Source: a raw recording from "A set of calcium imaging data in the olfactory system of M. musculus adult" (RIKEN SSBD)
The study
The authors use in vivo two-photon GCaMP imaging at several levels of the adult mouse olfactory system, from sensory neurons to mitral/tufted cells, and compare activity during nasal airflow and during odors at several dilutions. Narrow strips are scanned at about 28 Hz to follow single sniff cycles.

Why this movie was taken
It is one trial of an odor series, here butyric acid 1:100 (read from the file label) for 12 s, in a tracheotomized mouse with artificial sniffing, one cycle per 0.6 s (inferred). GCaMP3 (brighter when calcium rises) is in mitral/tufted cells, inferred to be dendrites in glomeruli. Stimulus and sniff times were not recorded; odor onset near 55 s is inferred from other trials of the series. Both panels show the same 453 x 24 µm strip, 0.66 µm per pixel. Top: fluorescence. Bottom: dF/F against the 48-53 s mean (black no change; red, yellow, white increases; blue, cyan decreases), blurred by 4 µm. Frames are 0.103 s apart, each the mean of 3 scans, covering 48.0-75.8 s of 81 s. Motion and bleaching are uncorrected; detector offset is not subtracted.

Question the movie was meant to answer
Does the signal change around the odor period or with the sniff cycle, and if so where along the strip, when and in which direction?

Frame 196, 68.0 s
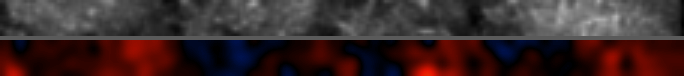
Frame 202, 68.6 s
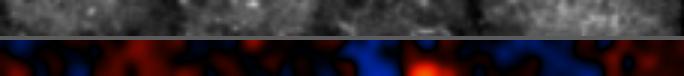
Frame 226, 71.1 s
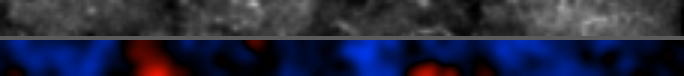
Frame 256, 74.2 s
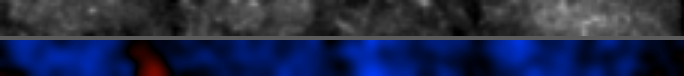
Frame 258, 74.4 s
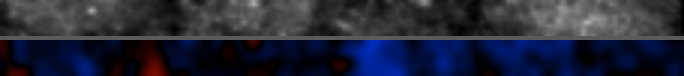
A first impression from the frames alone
Odor is followed by loss of both baseline calcium and the airflow pulse in the most strongly driven glomerulus. Frames: this part goes from near baseline at 68.0 s to about 15% below it and stays low to 75.8 s with hardly any pulse, while one and two keep pulsing. Before odor three swung 7-10% per cycle, afterwards 2-3%. Bleaching or a shared drift would not select this region or remove its rhythm. Inference: adapted sensory neurons that also carry the airflow response, presynaptic inhibition of their terminals, or inhibition or afterhyperpolarization of the tufts. The loss would make this odor channel blind to airflow for many sniffs. An axial shift is not fully excluded, because the oblique fibre seen here before odor is no longer evident afterwards.

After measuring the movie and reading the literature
Strongest odor channel stops following airflow after odor
After 12 s of a strong odor, the one of four glomeruli (input units of the smell center) that responded most kept only about 10-35% of its pulse with each airflow cycle and stayed dimmer than before for the 8 s that could be seen, in all four trials of one mouse, while the other three kept 43-95% of theirs.

What is missing comes first. There is no blank trial, no other odor or dose, no second animal, no reference dye and no recording of the sensory terminals. The movies can show what follows the odor, not why.

In a mouse whose nose is ventilated artificially, four glomeruli in the strip brighten once per airflow cycle. After butyric acid, glomerulus three stands out in 4 of 4 trials. Its left part keeps 15-33% of its pulse and its upper right part 9-35%. Its left part settles 23-28% below the pre-odor level. All 20 two-cycle windows in each part lie below the lowest window before odor. A pulse of the old size added to the after-odor trace is recovered, so the method would have seen one. Averaging three scans cannot create the change, as it acts equally before and after.

The loss is not exclusive. Glomerulus four keeps 43-60%, glomerulus one about 75%, glomerulus two 63-95%. Glomerulus three had the largest absolute odor rise, but a dim strip beside glomerulus one had a larger percentage rise and kept half or more of its pulse. There is no reliable rule that more drive means more loss.

A focus shift was the main worry, because an oblique fibre vanished. The image of glomerulus three did change, and some bright landmarks dimmed. Yet shifts stayed within 1 um, glomeruli one and two kept their image, a weakly pulsing fibre in glomerulus three kept its brightness, and the after-odor picture is close to the pre-odor trough picture with more of the pulsing part removed (r=0.94-0.98). Lost baseline and lost pulse may thus be one thing: the tonic sum of sniff responses. A shift is unlikely, not excluded.

On timing I correct my first version. A narrower window shows the pulse mostly gone when calcium is near baseline, 4 of 4 trials, rather than well above it. Low resting calcium alone is therefore not a full explanation.

Adaptation of sensory neurons that carry both odor and airflow responses is my best guess, at about even odds. It fits cAMP-dependent mechanical responses and peripheral habituation. Strong pulses late in the odor, the halved glomerulus four and a fibre that stays bright leave bulb inhibition open.

Suppression of odor-excited glomeruli after odor is known (PMC13066794). What I did not find in print is loss of the clean-air pulse there. The source paper was not opened and may show it. Recovery lies beyond the excerpt. Imaging terminals or glutamate, with a blank trial, would decide.

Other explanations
1. Bulb inhibition, of terminals or of tufts (about 30%). For: G4 is halved although its odor rise resembles that of G2; a bright fibre at the lower edge of G3 is +88, +17, +88, +112% at 69 s in trials 7-10, so not all labelled processes behave alike. The weak case, trial 8, has the strip shifted about 3 um. Against or neutral: suppressed mitral/tufted calcium nearly always comes with reduced glutamate (PMC8059884), which fits adaptation or presynaptic inhibition.
2. Afterhyperpolarization or raised threshold of mitral/tufted cells (about 12%). No test here.
3. Axial shift or swelling (about 5%). For: G3 image correlation falls to 0.65-0.87 early and 0.82-0.92 late, with best shifts of 0.5 px (1 um) in three trials; bright landmarks outside the claim also dim (G1 spot to 0.74-0.94, G3 upper spot to 0.81-0.88). Against: G1 and G2 still correlate at 0.95-0.98 late (0.90-0.97 early); a weakly pulsing G3 fibre stays at 0.95-1.10 of its brightness while the oblique fibre falls to 0.59-0.74 (fibre positions chosen from the images); the change recurs and resets. A z-stack or reference dye is missing, so it is not excluded.
4. Bleaching or drift (about 1% for the G3 pulse loss). G3L starts trials 7-10 at 0.160, 0.151, 0.166, 0.177. Against my reading: G3L slopes down before odor in trials 8 and 9 (-1.3, -0.75%/s), but up in 7 and 10 (+0.5, +0.6) with the same later drop. The 2-12% fall in G1 and G2 may be drift.
5. Airflow lost only over the patch feeding G3 (about 2%). Neighbors keep the rhythm at 1.67 Hz; local flow was not measured.

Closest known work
NEAREST, opened in passages: PMC13066794. Awake Thy1-GCaMP6f mice, mitral/tufted glomerular imaging, 5 s odors; odor-excited glomeruli are suppressed after odor ends. Same: OFF suppression of the driven glomerulus. Left as new: in the passages read, no airflow-locked pulse is measured; here that pulse is followed at fixed sniff rate and is lost.
PMC4585128 (passages): 30 s odor lowers later odor responses (70% at 1 min, recovered by 6 min), attributed to sensory neurons. Differs: tests odor, not clean airflow.
PMC7198493 (passages and a long section): mechanical responses of mouse sensory neurons need cAMP; neurons lacking OMP are silenced by repeated stimulation. Differs: no odor-then-airflow test in what was read.
PMC8059884 (passages): suppression with reduced glutamate.
PMC13116878 (passages and a section): basal glomerular activity depends partly on airflow.
PMC8474650 and PMC3610170 (passages): no matching result in the passages read.
Patterson, Lagier and Carleton 2013 (odor afterimage): cited there, not opened.

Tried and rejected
- My earlier statement that G3L had lost its pulse while 12-18% above baseline: withdrawn. That window overlapped the odor decay; in a narrower one the mean is -1 to -7%. In trial 10 the wide window still held a 6.8% pulse. In G3R above baseline (+9 to +22%, 67.6-68.8 s) 2.2-5.1% remains of 8.7-9.6%, so the pulse there is reduced, not gone.
- 'A fibre that does not pulse': corrected; it pulsed at about 2.5-6.5% and also lost its pulse.
- 'Only the part facing glomerulus two': rejected; upper right G3 loses it too.
- 'Neighbors unaffected': rejected; G4 is halved, G1 loses a quarter.
- 'More odor drive, more loss': not supported; whole-strip rho -0.58, -0.56, -0.15, -0.59 rests on G3.
- Motion as the pulse: in G3 the pulse map follows brightness (r=0.68) rather than edges (r=0.14).
- Saturation: 0.03-0.04% of gray values at 255.
- Excerpting, projection and averaging: there is no z-projection. Averaging of 3 scans and smoothing act equally before and after. The excerpt hides recovery after 75.8 s. Uncorrected offset changes the baseline percentage, but not the ratio of absolute pulse amplitudes.

